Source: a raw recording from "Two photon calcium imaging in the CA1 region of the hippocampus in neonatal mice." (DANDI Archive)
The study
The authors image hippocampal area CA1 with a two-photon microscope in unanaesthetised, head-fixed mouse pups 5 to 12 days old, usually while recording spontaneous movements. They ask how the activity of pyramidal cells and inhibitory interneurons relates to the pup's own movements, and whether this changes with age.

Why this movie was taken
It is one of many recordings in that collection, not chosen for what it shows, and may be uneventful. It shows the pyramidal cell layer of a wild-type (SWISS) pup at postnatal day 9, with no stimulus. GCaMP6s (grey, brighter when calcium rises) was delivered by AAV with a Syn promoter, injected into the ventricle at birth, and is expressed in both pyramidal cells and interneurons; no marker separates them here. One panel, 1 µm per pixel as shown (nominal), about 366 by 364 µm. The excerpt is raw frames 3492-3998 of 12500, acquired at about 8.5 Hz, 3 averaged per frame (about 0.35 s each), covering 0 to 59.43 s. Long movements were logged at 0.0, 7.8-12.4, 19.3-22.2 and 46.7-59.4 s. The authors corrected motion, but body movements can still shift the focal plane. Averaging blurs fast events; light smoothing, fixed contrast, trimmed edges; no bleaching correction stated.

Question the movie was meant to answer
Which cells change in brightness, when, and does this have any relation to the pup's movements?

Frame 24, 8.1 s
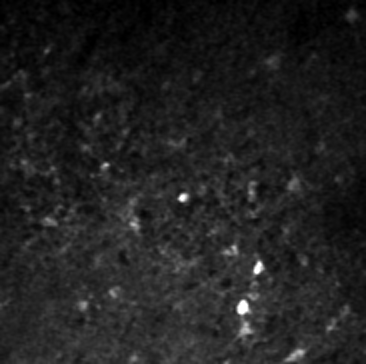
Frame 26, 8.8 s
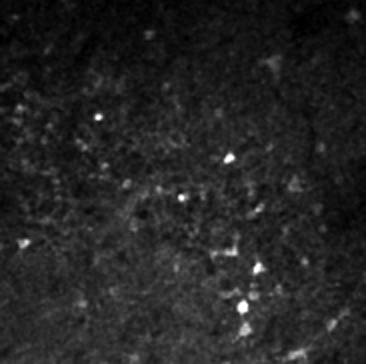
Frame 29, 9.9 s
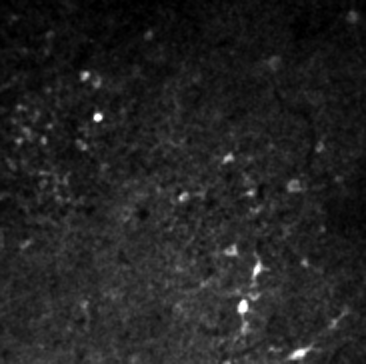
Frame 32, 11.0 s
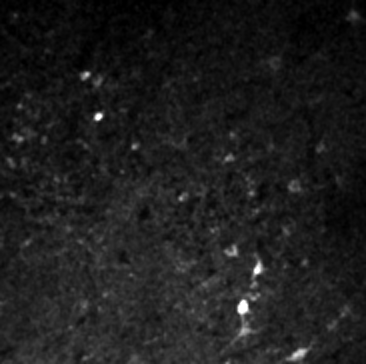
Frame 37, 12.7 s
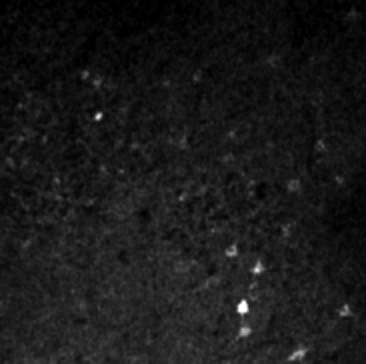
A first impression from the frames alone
A local bushy hot spot accompanies both broad activations, and a star-shaped cell appears nearby afterwards. Frames: a local irregular haze is visible at 8.1-8.8 s and a stronger fibrous patch at 40.3-42.5 s, both during the two broad rises. A thin process is seen near it at 43.5 s and a branched star-shaped cell at 45.6 s. The notes treat the broad rise as field-wide and do not explain this local structure. Inference: it could be the dendritic or axonal arbor of an interneuron just out of focus, a convergence zone of active neuropil, or, less likely with a Syn promoter, a glial process field. The exact positions differ by roughly 10-20 µm, so identity is uncertain.

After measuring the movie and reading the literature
A hazy hot spot mixes several neighbouring structures
In one 9-day-old mouse pup's hippocampus, a small fibrous patch clearly lit up with one of two broad bursts of activity, while the glow at the first burst was mostly a different small body and a star shape seen later was a third form beside it; overlapping pieces of ordinary nerve cells are the likeliest explanation, but a single cell's branches are not ruled out.

What is missing comes first: without a z-stack or cell marker, which cell makes the haze, and why, is untested, and my test of whether haze and star are separate came out mixed.

At postnatal day 9, CA1 brightens broadly twice in this minute, near 6-10 s and 39-43 s. The first reader saw a hazy hot spot both times and a star-shaped cell afterwards.

The strong fibrous haze holds for 1 of 2 broad events. At 40.3-41.7 s the patch, about 40 µm across, exceeds its surroundings more than any of 422 other positions, and is the movie's strongest diffuse event. It has an oblique process and finer fibres. Focus change does not explain it: resting texture and the dark hole are stable, shift is at most 0.2 px, and no movement was logged for 17 s before.

At 8 s the light is mostly a compact body about 10 µm away that is quiet at 40 s. With it masked, a weak haze remains at 8.1-8.8 s (top 4%), partly like the 40 s pattern (r 0.54, but only the 78th percentile). In 0 of 3 smaller rises is the patch clear, and it does not lead its surroundings.

The star form belongs only to 45-46 s: its template gives 0.96-0.98 there and at most 0.17 in either broad event. Yet the patch relights with it, even with the star masked (0 of 422 positions as high; r 0.75, 83rd percentile). Some of that is the process or star glow, but one shared arbor is not excluded.

A companion movie of the same pup overlaps the field. At the registered place the 40 s pattern beats 95% of other places in 4 of 8 episodes, but only 1 of 8 (near 50 s) survives correction, and its margin over the next-best place is small. A round cell body lies within 1-2 µm of the star's place. I infer that the star is that neuron's dendrites at another depth. It correlates weakly with the process (0.21), suggesting two cells.

The best reading, about 60%, is overlapping pieces of several neurons near the layer edge, each joining some events; a single neuron's arbor is the main rival, about 25%. Frame averaging and optical depth could themselves merge such pieces. An astrocyte is unlikely given the promoter and fast kinetics.

The passages read of the source paper do not report the patch; masks with processes were replaced by cell-body outlines. The nearest opened paper, DeepCINAC, already describes overlapping co-active cells and neuropil confounds in such movies. What is new is only this one example, in one pup.

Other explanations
(a) One neuron's arbor gives both haze and star. FOR: adjacent; with star and body masked the patch is still lit at 45-46 s (+64.0, 0 of 422 positions) and resembles the 40 s map (r 0.75, 83rd percentile). AGAINST: few pixels remain after masking, some holding the process or star glow; 83rd percentile is not exceptional; star form absent at 40 s (r at most 0.17); process and cell weakly correlated in 691 (0.21). About 25%.
(b) Neuropil convergence zone lit by broad events. FOR: process-pixel trace correlates 0.81 with field median, 0.59 without the two events; weak haze at 8.1-8.8 s (top 4%). AGAINST: 0 of 3 smaller rises clear. About 10%.
(c) Focus or body movement. AGAINST at 40 s: no logged movement 22.2-46.7 s, unchanged texture, sub-pixel shift. At 8.1-8.8 s a movement was logged, so the weak haze there is less safe, though brightening began at 6-7 s. About 3%.
(d) Astrocyte. FOR: bushy and star shapes beside a hole that may be a vessel. AGAINST: Syn promoter, star rise within about one frame, decay in about 1.5-2 s, round bright cell body at the star site in 691. About 2%.

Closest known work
Nearest opened: PMC7438055, DeepCINAC (passages): CA1 pup two-photon movies; says adjacent cells are co-activated with overlap in space and time and names neuropil activation as a confound. Same kind of explanation; differs in treating cell bodies. Left as new: only this one example of a fibrous patch and its timing.
PMC9363116 (opened, passages): same dataset; population events, and separately labelled GABAergic axons active after movement. Differs: no mixed-label local haze; the 40 s event has no logged movement.
PMC4949683 (opened, passages): early-born GABA neurons in pup hippocampus have branched dendrites and long axons in the first week. Makes an arbor plausible; no in vivo process imaging in the passages read.
PMC5823956 (FISSA) and PMC6664352 (signals from somata, axons, dendrites): not opened, abstracts only; background on out-of-focus neuropil.
PMC6338468: not opened, abstract only; collective interneuron neuropil in striatum, not a local patch.

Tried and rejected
My first claim that 8 s, 40 s and the star are three wholly different structures was narrowed: masking the 8 s body raises its likeness to 40 s (0.03 to as much as 0.54, 78th percentile) and the patch is also lit with the star. First disc guess at (125,245) missed the patch. A median-based detector was dominated by cell bodies, so a 35th-percentile version was used. Movement: process pixels averaged 236 in logged movement, 246 when still, so no positive link. Haze as leader: rejected. E2-star coarse correlation 0.56 is ordinary (65th percentile). Partial-correlation maps do not prove one cell. In 691 the raw haze score was high at 33 s (+51.3) and 39 s (+69.4), but the bright cell lies inside that window, so it is not counted; a haze box away from it peaked near 34 s, unrelated to the cell (r -0.01). The 691 best match at about 50 s (0.56) barely beats a distant place (0.54) when placed freely.
Processing: averaging three frames and smoothing could merge neighbouring elements and blur fast order within 0.35 s, and projection through the optical depth could superimpose cells; fixed contrast and trimming cannot create a patch in one place. The 59 s excerpt gives only two large events, so recurrence is poorly tested.

